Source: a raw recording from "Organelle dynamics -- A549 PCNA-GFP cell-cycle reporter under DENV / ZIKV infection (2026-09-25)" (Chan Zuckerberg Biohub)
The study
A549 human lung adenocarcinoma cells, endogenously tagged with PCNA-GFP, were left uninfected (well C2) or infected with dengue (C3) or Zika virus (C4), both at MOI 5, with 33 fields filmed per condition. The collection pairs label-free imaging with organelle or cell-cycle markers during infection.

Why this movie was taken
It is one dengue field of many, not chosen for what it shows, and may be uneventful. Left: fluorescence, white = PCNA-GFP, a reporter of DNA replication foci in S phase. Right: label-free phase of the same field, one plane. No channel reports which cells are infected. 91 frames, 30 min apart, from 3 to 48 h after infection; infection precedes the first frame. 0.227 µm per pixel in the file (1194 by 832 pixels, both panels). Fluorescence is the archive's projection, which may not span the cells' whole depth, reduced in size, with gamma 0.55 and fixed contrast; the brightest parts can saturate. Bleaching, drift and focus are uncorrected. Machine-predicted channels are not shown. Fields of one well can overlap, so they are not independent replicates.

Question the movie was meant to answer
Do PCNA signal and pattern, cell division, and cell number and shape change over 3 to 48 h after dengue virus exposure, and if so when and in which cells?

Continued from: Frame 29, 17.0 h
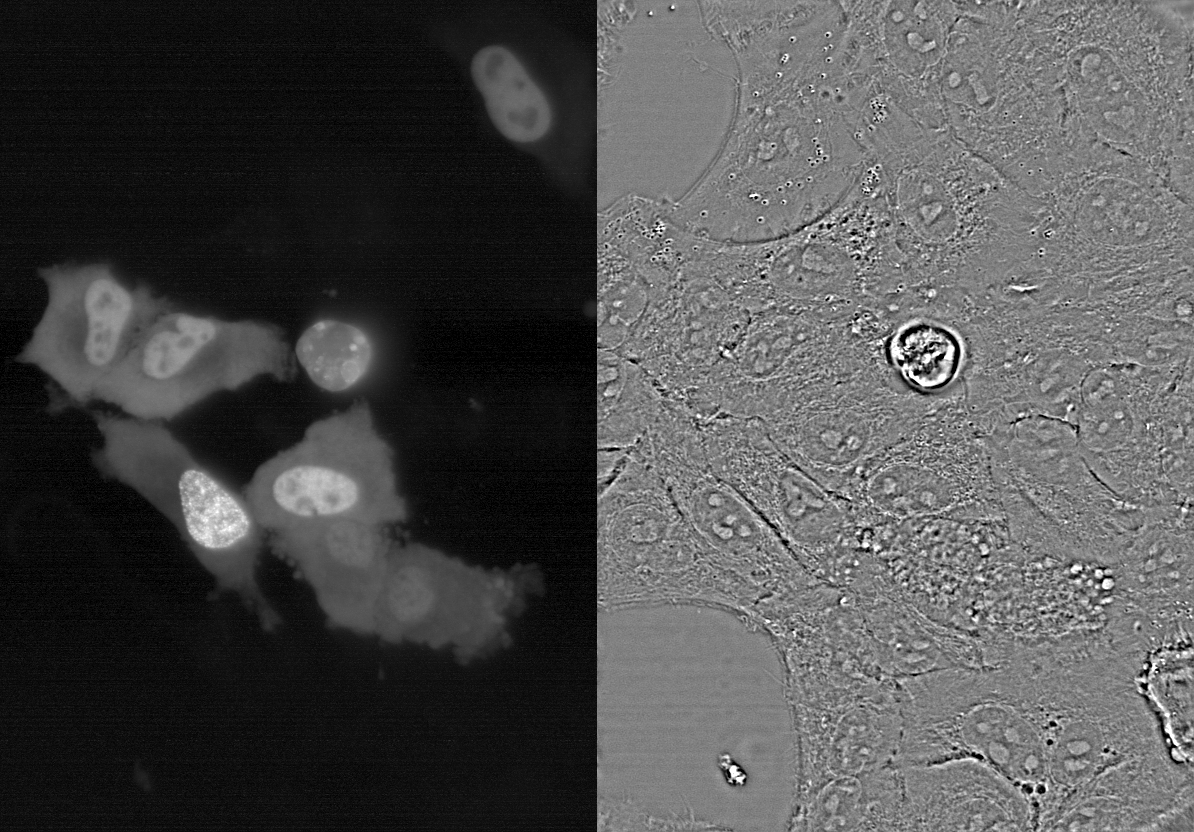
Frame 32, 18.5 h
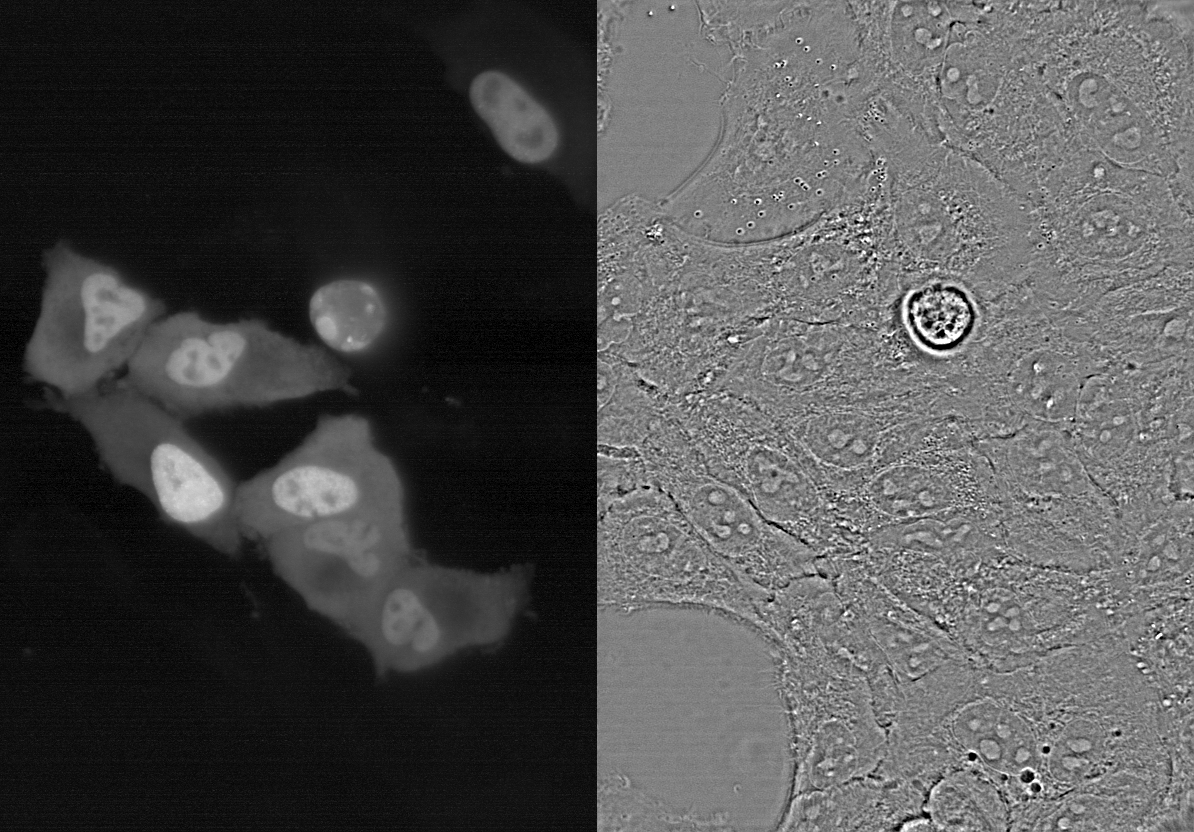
The densely focal older daughter unloads PCNA from its replication sites, more likely by pausing than by finishing S phase. Its foci are coarse and bright at 17.5 h, a fine mottle at 18.0 h and nearly gone at 18.5 h, while the nucleus stays bright and sharply bounded, so defocus or PCNA loss is unlikely. Only about 7 h have passed since its foci appeared, against roughly 13 to 15 h for whole S phases in uninfected cells of this experiment, and the large late-S clumps did not appear first. Re-formed foci or mitosis would decide. Its sister shows only weak mottling and remains ambiguous.

The lower-right daughters settle into early G1: by 18.0 h their nuclei exceed the cytoplasm in PCNA and show nucleoli, while blebs and coarse surface texture subside. One nucleus is irregularly lobed. The upper-left daughters stay focus-free.

The dying sphere still retains PCNA-GFP, arguing against complete lysis. A cell without detectable PCNA-GFP rounds at the lower edge by 18.0 h and looks cleft at 18.5 h, probably dividing.

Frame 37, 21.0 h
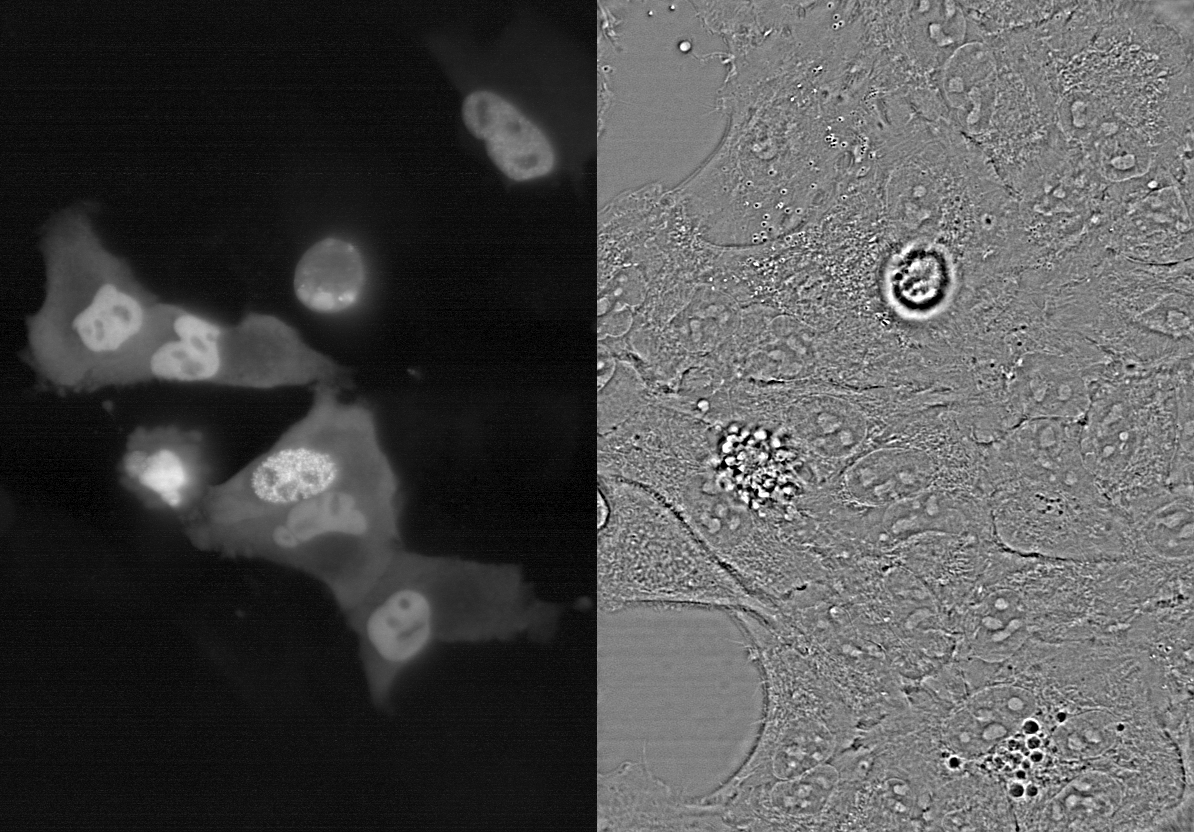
The older daughter that had unloaded its PCNA dies instead of reaching mitosis, which strengthens the reading of interrupted replication. Its nucleus stays large and bright, regains only slight granularity by 20.5 h, then collapses by 21.0 h into a compact, intense mass within a heavily blebbing body. The first dying cell followed the same order: foci lost without large late-S clumps, granularity partly restored, then sudden collapse. In uninfected nuclei followed through S phase, foci soften over hours but do not vanish, so stalled replication before apoptosis is plausible in both; dengue remains unproven as the cause.

Its sister builds a dense, bright focal pattern from 19.5 h, now clearly replicating again. The dim upper-right nucleus, focus-free since 3 h, shows sharp foci at 19.0 h, probably S-phase entry after a G1 of at least 16 h. They blur at 19.5 h and fade by 20.5 h while its neighbours stay sharp, so early replication seems to stall there too.

A PCNA-negative cell forms a metaphase plate at 19.5 h and has respread by 20.5 h, probably after dividing. Round vesicles multiply in an unlabelled cell; uninfected fields show similar clusters. The newer daughters remain focus-free, consistent with G1.

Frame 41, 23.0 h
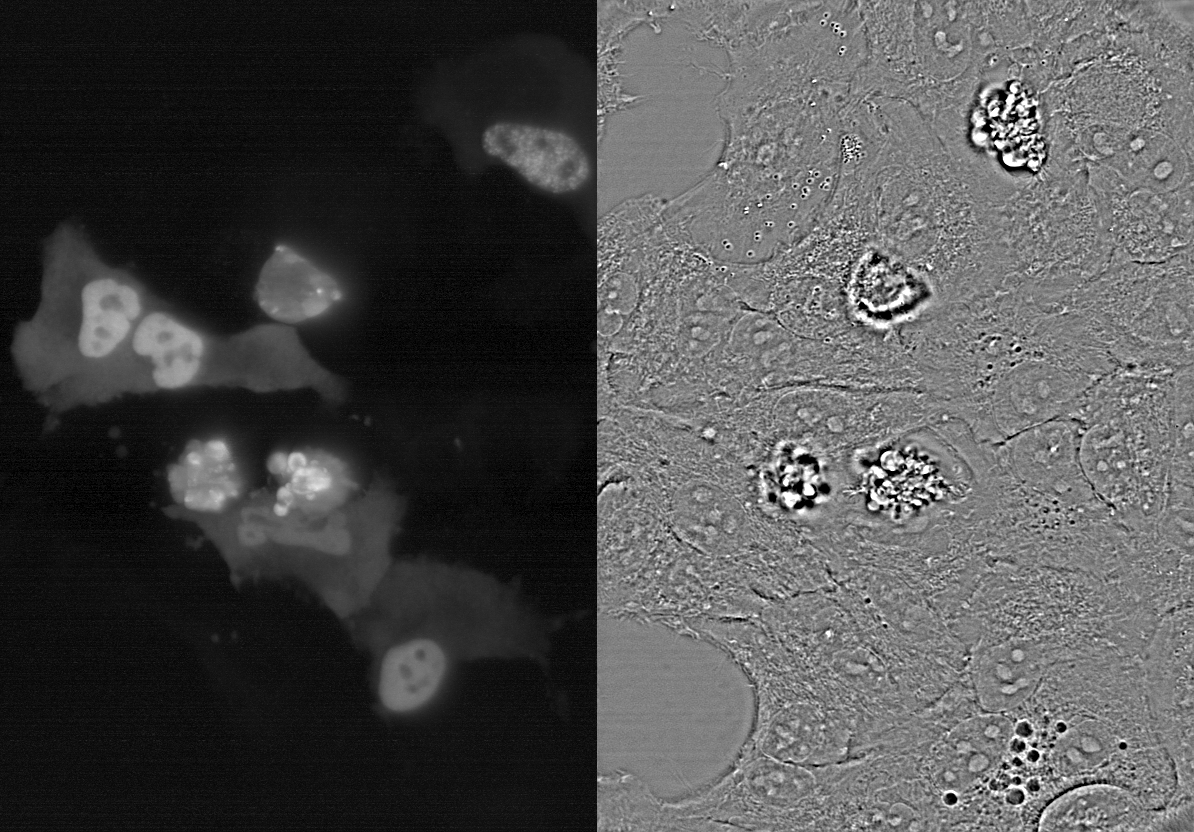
The second older daughter dies in S phase, within about 2 h of its sister. Dense PCNA foci persist to 22.0 h and are still recognisable at 22.5 h as the cell retracts and blebs. By 23.0 h its nucleus has broken into bright rounded bodies, consistent with apoptosis. Foci were not lost immediately before death this time, although this nucleus too had been nearly smooth from 14 to 17 h before its foci returned. Unloading just before collapse is therefore not a necessary prelude, but interrupted replication is shared. The sisters' similar timing could reflect inherited damage, stress or infection, or chance.

The first sister's nucleus fragments by 21.5 h and shrinks into a blebbed remnant. A cell without detectable PCNA-GFP, toward the upper right, bursts into blebs at 22.5 h and contracts further by 23.0 h, so death is not confined to labelled cells. Another, beside the lower-left gap, is a sphere at 21.5 h and flat by 22.0 h, probably dividing. Death and division thus run side by side.

The upper-right nucleus regains foci from 22.0 h, so its earlier fading probably was not S-phase exit. The four newer daughters remain focus-free, still fitting G1; the lobed nucleus looks dimmer at 23.0 h, perhaps partly because its overlapping neighbour retracted.

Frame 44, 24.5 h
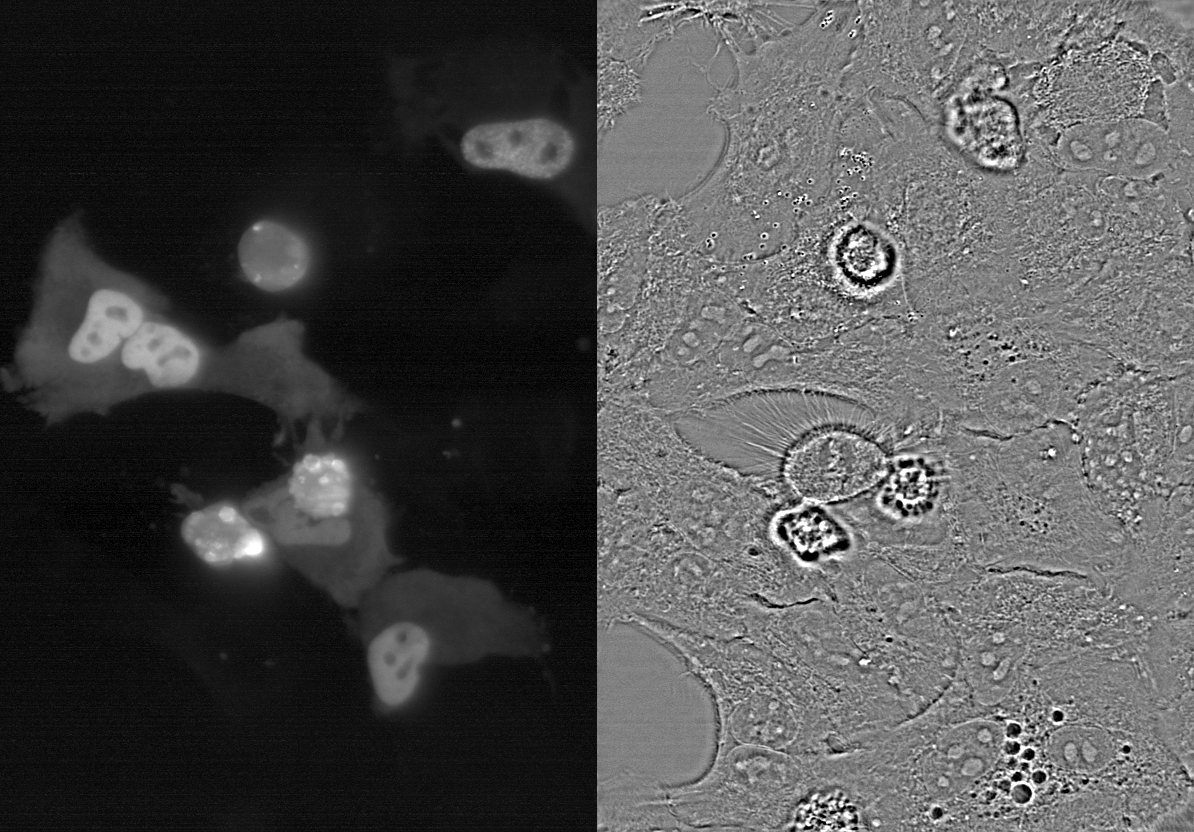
Cell death continues, mostly in cells without detectable PCNA-GFP, while the dead sisters break down further. Their blebs consolidate into compact masses, and one concentrates PCNA-GFP into an intense cap. The first cell to die is still a PCNA-retaining sphere, while the unlabelled upper-right cell loses its sharp blebs, perhaps as it swells and lyses. Another unlabelled cell at the lower edge is blebbing by 23.5 h, probably dying too.

Beside the dead sisters, an unlabelled cell contracts abruptly between 24.0 and 24.5 h, leaving radiating retraction fibres across bare substrate. This could be mitotic rounding or the start of death; a metaphase plate or blebbing would decide.

The lobed-nucleus daughter has a small separate nuclear body, clearest at 23.5-24.0 h, suggesting missegregation in its earlier division. Its nuclear PCNA barely exceeds the cytoplasm, unlike its sister's, so import or envelope integrity may be impaired. The other newer daughters remain focus-free. The upper-right nucleus's foci soften again, but after its previous fade this cannot be called S-phase exit.

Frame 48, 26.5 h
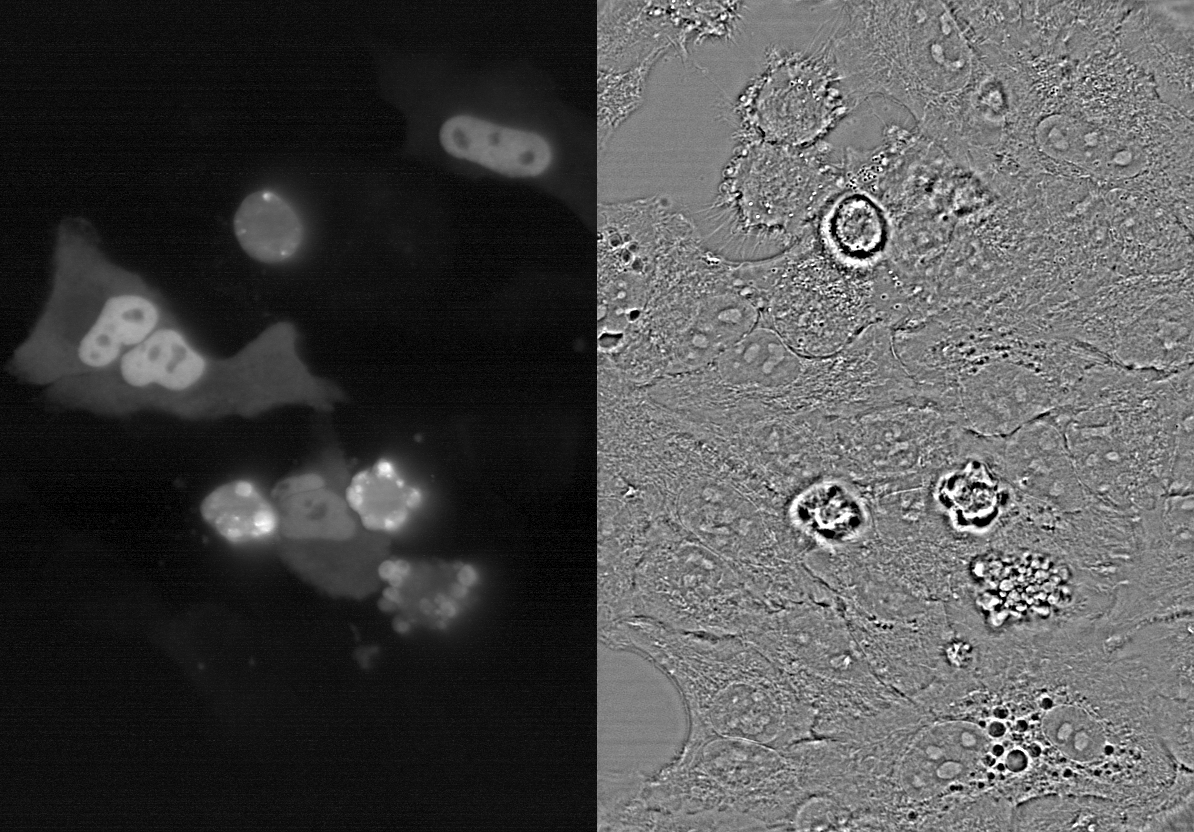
Death now reaches a cell with no replication foci, while other cells still divide. The lower-right daughter, sister of the lobed-nucleus cell, has a smooth PCNA-filled nucleus with nucleoli through 25.5 h. By 26.0 h its body has retracted and blebbed around a rounded nucleus, and by 26.5 h the nucleus is gone and PCNA-GFP lies in scattered blebs. This apoptosis-like death, about 9.5 h after division and probably in G1, shows that active replication is not required.

The lobed sister survives with separate nuclear bodies and weak nuclear PCNA, supporting missegregation. The upper-left daughters remain focus-free about 11 h after division, already a longer apparent G1 than the first pair's 5 h. The upper-right nucleus stays smooth from 25.0 h. Its interrupted foci spanned only about 6 h and never formed large late-S clumps, so a renewed pause is likelier than G2.

The unlabelled cell that contracted by 24.5 h has respread by 25.0 h, favouring mitosis over death. A second is round at 25.0 h and spread by 25.5 h, and a third rounds by 26.0 h and becomes two blebbing, spreading daughters by 26.5 h. The dying unlabelled upper-right cell collapses into debris, consistent with lysis.

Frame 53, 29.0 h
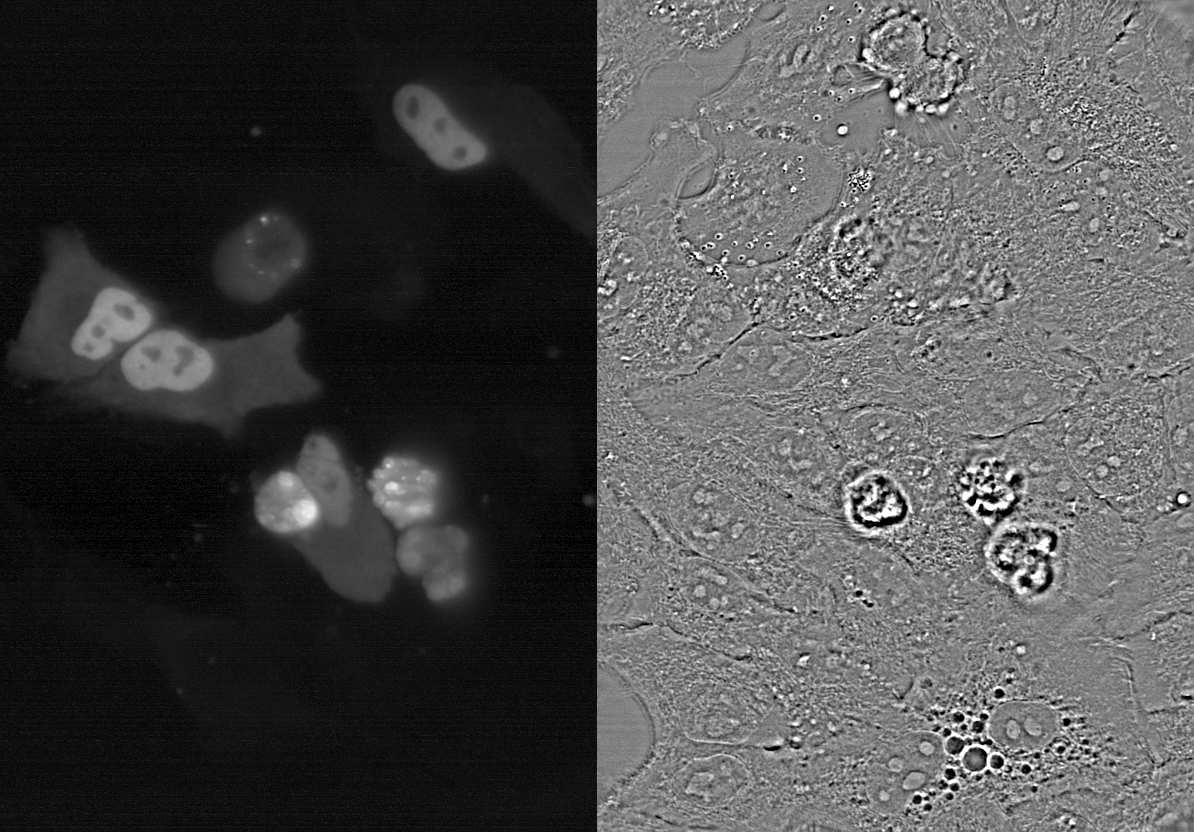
The first cell to die finally loses its rounded, refractile form, about 15 h after it collapsed. It stays a compact sphere through 28.5 h, but by 29.0 h its halo has gone and a dim, PCNA-containing balloon bulges beside granular remains with a few bright specks. This fits secondary necrosis, when an uncleared apoptotic cell swells and its membrane fails, although some PCNA-GFP is still held back. The dead G1 daughter's scattered blebs merge into a few large lobes by 28.0-29.0 h.

Division still continues: an unlabelled cell at the upper edge has drawn in smoothly at 28.5 h and is two apposed, blebbing bodies at 29.0 h, probably late cytokinesis. The previous unlabelled pair has flattened by 27.5 h.

The upper-left daughters remain focus-free 13.5 h after division, so delayed or arrested G1 is increasingly plausible. The upper-right nucleus has stayed smooth for 4 h without mitosis, leaving its G2 assignment uncertain. The lobed sister narrows and reshapes but survives. No new labelled cell dies.

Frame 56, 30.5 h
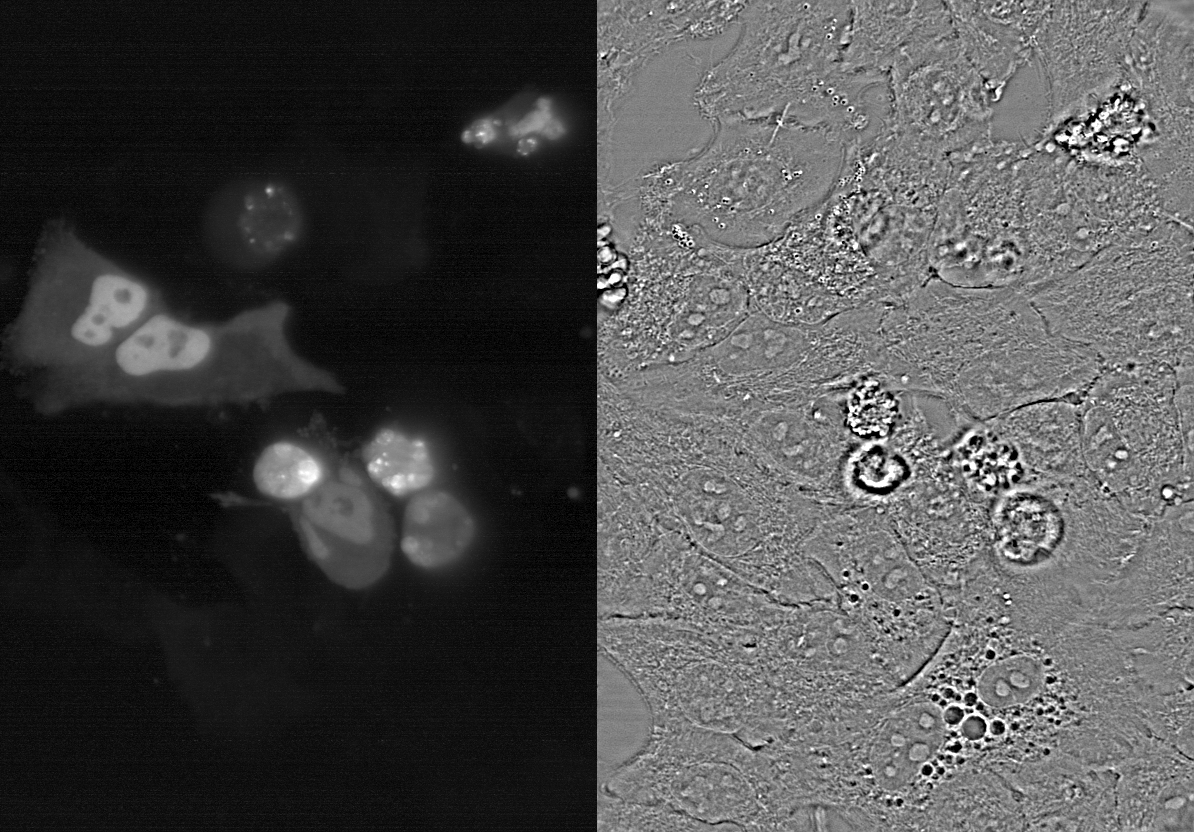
The upper-right cell, whose nucleus had stayed smooth and free of foci, dies without entering mitosis. By 29.5 h its body has retracted and its nucleus has shrunk. The nucleus is a compact, clumpy mass inside a sphere at 30.0 h, then breaks into irregular PCNA-bright bodies by 30.5 h. PCNA stays concentrated in the nucleus during rounding, which argues against mitotic envelope breakdown and favours apoptosis. Its earlier G2 assignment stays unproven, since a stalled cycle would look similar.

Two cells without detectable PCNA-GFP, one beside a dead sister and one at the left edge, also bleb and contract, probably dying. Several deaths in 1.5 h suggest mounting stress, but uninfected fields are needed to implicate dengue.

The G1 daughter's remains merge into a smooth sphere, as the first dead cell's did before it lysed; that cell's balloon now dims, consistent with leakage. The lobed sister broadens, exposing several nuclear bodies. The upper-edge mitotic pair flattens, and the upper-left daughters remain focus-free 15 h after division.

